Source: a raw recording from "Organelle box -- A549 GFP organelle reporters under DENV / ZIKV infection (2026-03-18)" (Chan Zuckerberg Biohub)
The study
Live A549 human lung adenocarcinoma cells, each well carrying one GFP-tagged organelle marker (MAP4, TOMM70, VPS35, ATG101, ATP1B3 or RAB11A), were imaged every 6 h under Dengue virus, Zika virus or no infection (two uninfected replicate wells).

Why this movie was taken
It is one of 9 fields of the Zika-infected RAB11A well (D6), part of a systematic collection and not chosen for what it shows. Other fields cover Dengue (C6) and uninfected controls (A6, B6). Two grey panels show the same field: left, GFP-RAB11A, a marker for recycling endosomes (spinning-disk maximum projection, which may not span the cells' whole depth; gamma 0.7, fixed contrast, brightest parts may saturate); right, label-free phase, one plane, reconstructed from brightfield. Scale 0.353 µm per pixel. Only 4 frames, at 0, 6, 12 and 18 h after the first; filming began a few hours after virus was added, exact time and dose not given. No channel reports which cells are infected. Cells can move, divide or detach unseen between frames. Bleaching, drift and focus are uncorrected. Fields of one well may overlap and are not independent replicates.

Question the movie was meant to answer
Do the distribution or brightness of GFP-RAB11A, or the shape and number of the cells, change over 18 h in a Zika-exposed well, and if so, how?

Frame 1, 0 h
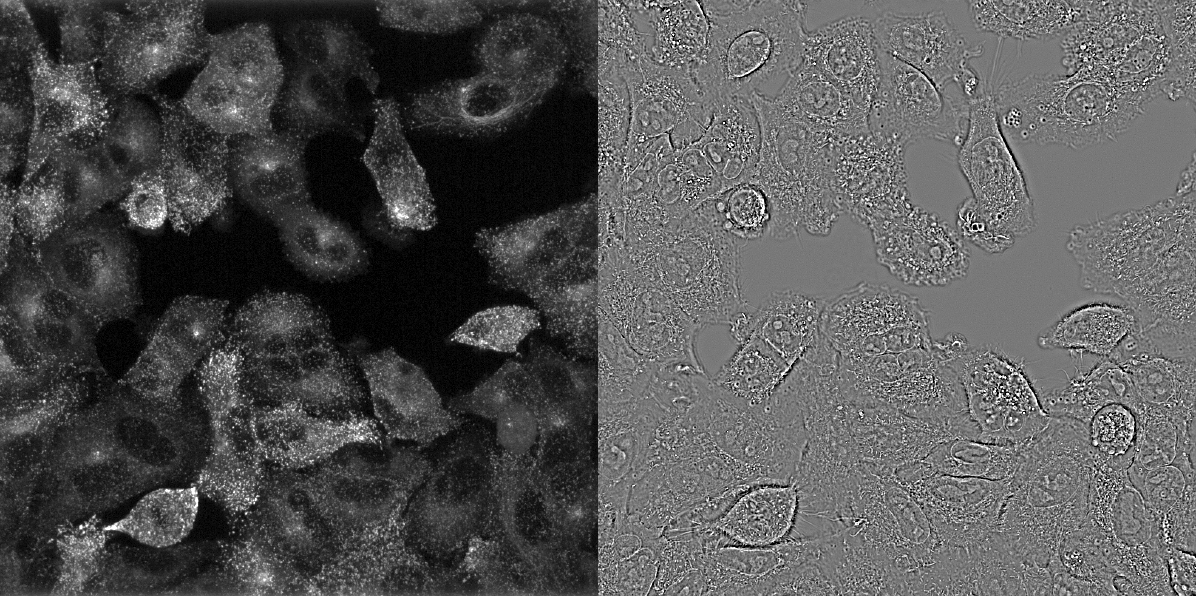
These A549 cells are lung epithelial cells sorting membrane through recycling endosomes, the compartment marked by GFP-RAB11A. This small GTPase, when GTP-bound, recruits motors and tethers that return internalised receptors and adhesion proteins to the surface. In many cells its vesicles gather around the centrosome and travel outward along microtubules. Zika replicates on ER membranes and leaves by the secretory route. In other work, infected cells can vacuolate, round up and die, and RAB11 has been linked to flavivirus exit, so the experiment asks whether this compartment or the cells change.

At this point most cells are spread and attached, forming a patchy sheet with a bare gap bordered by broad, flat margins. RAB11A sits on many small puncta throughout the cytoplasm, and several cells also hold a brighter cluster beside the nucleus, probably the pericentrosomal recycling compartment. Other cells have mostly dispersed or diffuse signal. Expression already differs greatly between neighbours, so brightness alone cannot identify infection. A few cells are compact or rounded; some are bright, partly perhaps because thicker cells add signal in projection, whereas one rounded cell near the gap is dim. They could be dividing, poorly attached, stressed or infected. With filming begun hours after virus addition, this is not a pre-infection baseline.

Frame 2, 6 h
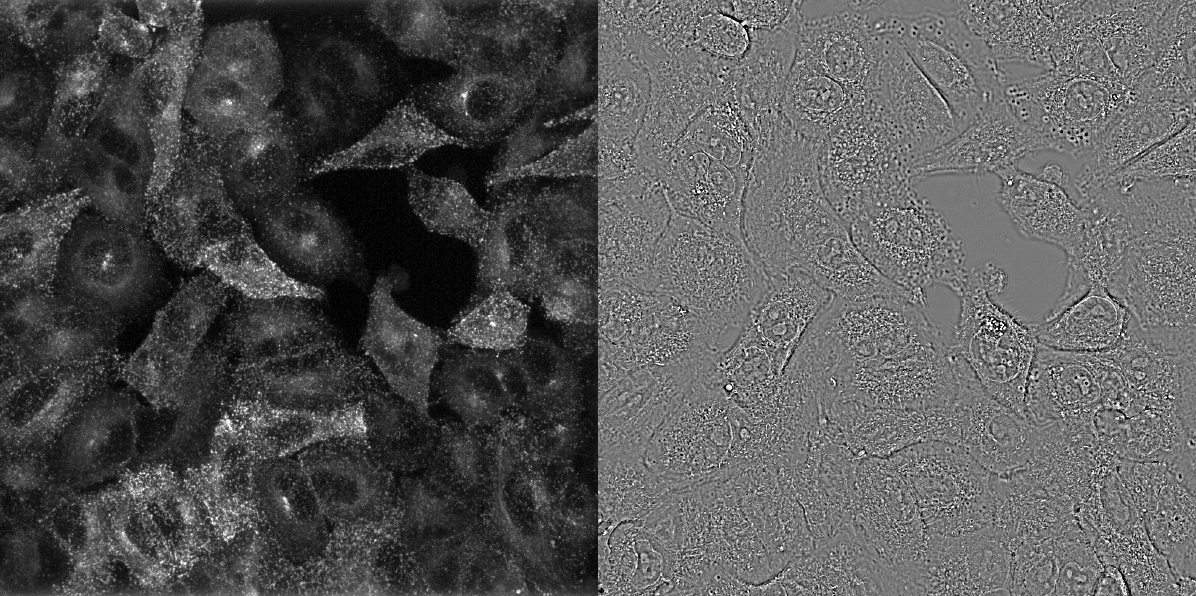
The sheet is closing its bare gap rather than falling apart. Cells have moved in from several sides, so uncovered substrate falls from about 12% to 3% of the field, leaving a small pocket edged by spread and tapered cells. A549 cells normally migrate and spread into free space, with adhesion turnover that may draw on RAB11A recycling. Division may also contribute, but 6 h spacing hides it.

Most of the compact cells seen earlier are no longer evident, although a different compact, bright cell now lies near the upper margin, so rounding comes and goes. Where the bright teardrop cell stood, flat cells with abundant puncta now lie. This favours spreading or post-mitotic flattening over death for at least some of them, although identities are uncertain and detachment remains possible. The bright cell at the gap margin has spread only a little and still looks thick. Its outline grew by roughly 10–25% while its mean RAB11A signal fell by about as much, so its total signal hardly changed. Flattening, not lower expression, explains its dimming.

RAB11A keeps its basic arrangement: scattered puncta, juxtanuclear clusters in several cells, and large differences between neighbours. There is no widespread rounding or vacuolation, which does not exclude early infection.

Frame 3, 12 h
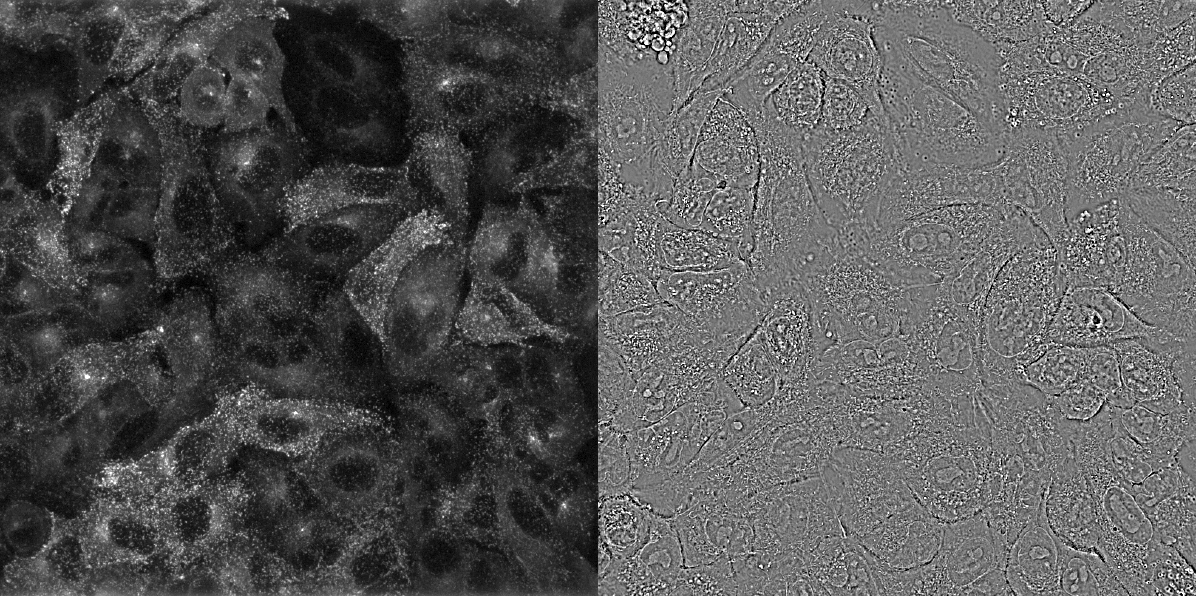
The cells have finished closing the gap, and a nearly continuous sheet now covers the field. Tapered and spread cells lie where bare substrate was at 6 h, so attachment and motility remain largely intact. Migration and spreading probably did most of this, but division contributes too: near the upper margin, two small rounded cells lie side by side, each with a compact RAB11A cluster near its nucleus. They are probably recent daughters rebuilding pericentrosomal recycling compartments, although mitosis itself was not caught.

RAB11A remains punctate, with juxtanuclear clusters in some cells and strong differences between neighbours. In two bright cells over the former gap, puncta crowd toward one end, perhaps reflecting polarised recycling during migration, though thickness could contribute.

One cell in the upper corner now looks coarsely blebbed or vacuolated in phase, without a matching bright RAB11A signal. It may be dying, but infection is only one possible cause, and such damage is not widespread.

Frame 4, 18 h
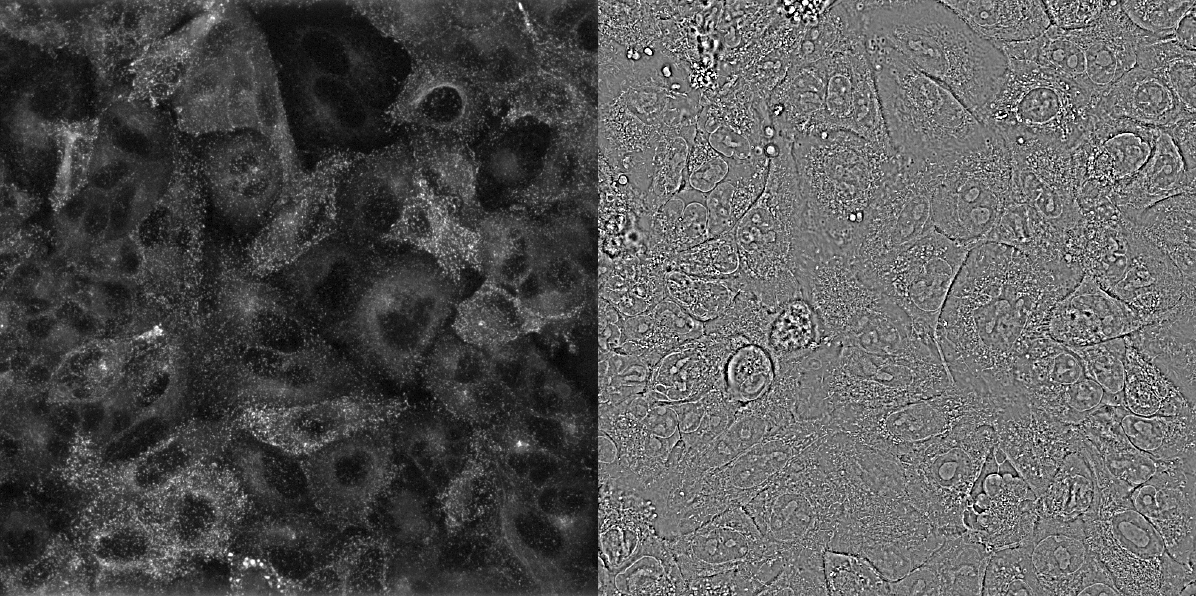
The sheet stays confluent, but more cells now look damaged. Near the upper margin the two small cells are no longer compact, and three closely packed nuclei lie there in flat cytoplasm, which fits daughters respreading beside their neighbour. Left of centre, two rounded cells, one coarsely granular, stand where an abutting, attached pair lay until now, probably that pair losing adhesion. An oval nucleus seems visible in the smoother one, which argues against mitosis unless it belongs to a cell beneath. In the lower right, another granular cell has pulled away from its neighbours and carries large clear blebs or vacuoles, with dim, diffuse RAB11A. The blebbed corner cell has left its place; a similar mass and raised debris lie along the upper and left margins. Death is likely in some of these, cause unknown.

RAB11A stays punctate and uneven in the sheet. A contracted cell at the lower margin is an exception, holding large, very bright RAB11A bodies, perhaps swollen or aggregated endosomes. Typical signal is unchanged; only the brightest areas are somewhat dimmer and clusters somewhat fewer. In a large central cell, the bright cluster that sat in a notch of its nuclear region at 12 h is now a hazier pool around it. Uninfected wells show similar or greater dimming, so that is not evidence of infection.

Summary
GFP-RAB11A marks recycling endosomes, which return internalised membrane, receptors and adhesion proteins to the cell surface. From 0 to 12 h, these A549 cells mainly behave as a healthy migrating epithelium. At 0 h, bare substrate makes up about 12% of the field and some compact cells stand among broad, flat ones. Spreading cells reduce the gap to about 3% by 6 h and close it by 12 h. Near the upper margin, two nuclei at 6 h become three at 12 h, with two small rounded cells that later flatten, so division probably added to migration and spreading. Recycling traffic probably supported this through adhesion turnover, but no cargo was followed.

RAB11A stays on scattered puncta in most cells, with juxtanuclear clusters in some and large differences between neighbours. Local damage appears later: a coarsely blebbed cell at 12 h, then at 18 h debris, two rounded cells where an attached pair had been, a retracting cell with large blebs or vacuoles, and a contracted cell with coarse, very bright RAB11A bodies. The surrounding sheet remains attached.

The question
The movie answers the descriptive question largely, the Zika question hardly. Cell shape and coverage change as the gap closes. A rough count by eye finds about 50 recognisable nuclei at 0 h and 75 at 18 h, so cell number probably rises by division, immigration or both. RAB11A shows no wholesale redistribution. Its median brightness within cells is steady, while the brightest 1% falls by about a fifth. Three fields from two uninfected wells lose 20–37% at that level and also fill in their gaps, so neither change points to Zika; flattening or bleaching suffices.

Rounded or blebbed cells are more evident at 18 h here and in one other field of this Zika well than in those uninfected fields. A second Zika field shows few, and one uninfected field also contains blebbed cells. The Zika fields start denser and share one well, so this is only a hint. In other work, A549 cells with intact RIG-I stayed confluent for 6 days after low-dose Zika (PMC7349056), so an intact sheet does not exclude infection. There is no pre-infection frame or infection marker.

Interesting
1. An upper-right cell, probably the same one throughout, keeps many round phase bodies near its nucleus. Its RAB11A forms a ring with thread-like tracks at 0 h, a cap at 6 h, a compact cluster at 12 h and a cap again at 18 h. The threads could be RAB11A carriers lined up on microtubules, and the bodies lipid droplets or vacuoles. Any link to Zika is unknown. Microtubule, lipid and lysosome dyes plus envelope or NS protein staining would test this.

2. Very dim, broadly spread cells with granule-poor cytoplasm occupy the upper centre at 12 and 18 h. Dim cells at that site already had under half the typical field signal at 0 h, so low reporter expression with thinning is likelier than new RAB11A loss. Total RAB11A staining and a volume marker would separate these.

3. At 12 h, RAB11A signal is about 1.4–1.6 times higher at one end of two cells over the closed gap, possibly delivering adhesion cargo during migration. My confidence is low because thickness could mimic this. Minute-scale imaging with labelled integrin and RAB11A depletion would test it.

4. The coarse RAB11A bodies at 18 h occur in a contracted cell at the lower margin and could be endosomes swelling or clumping as it detaches. A cargo uptake assay with a death marker would tell this from autofluorescent debris.

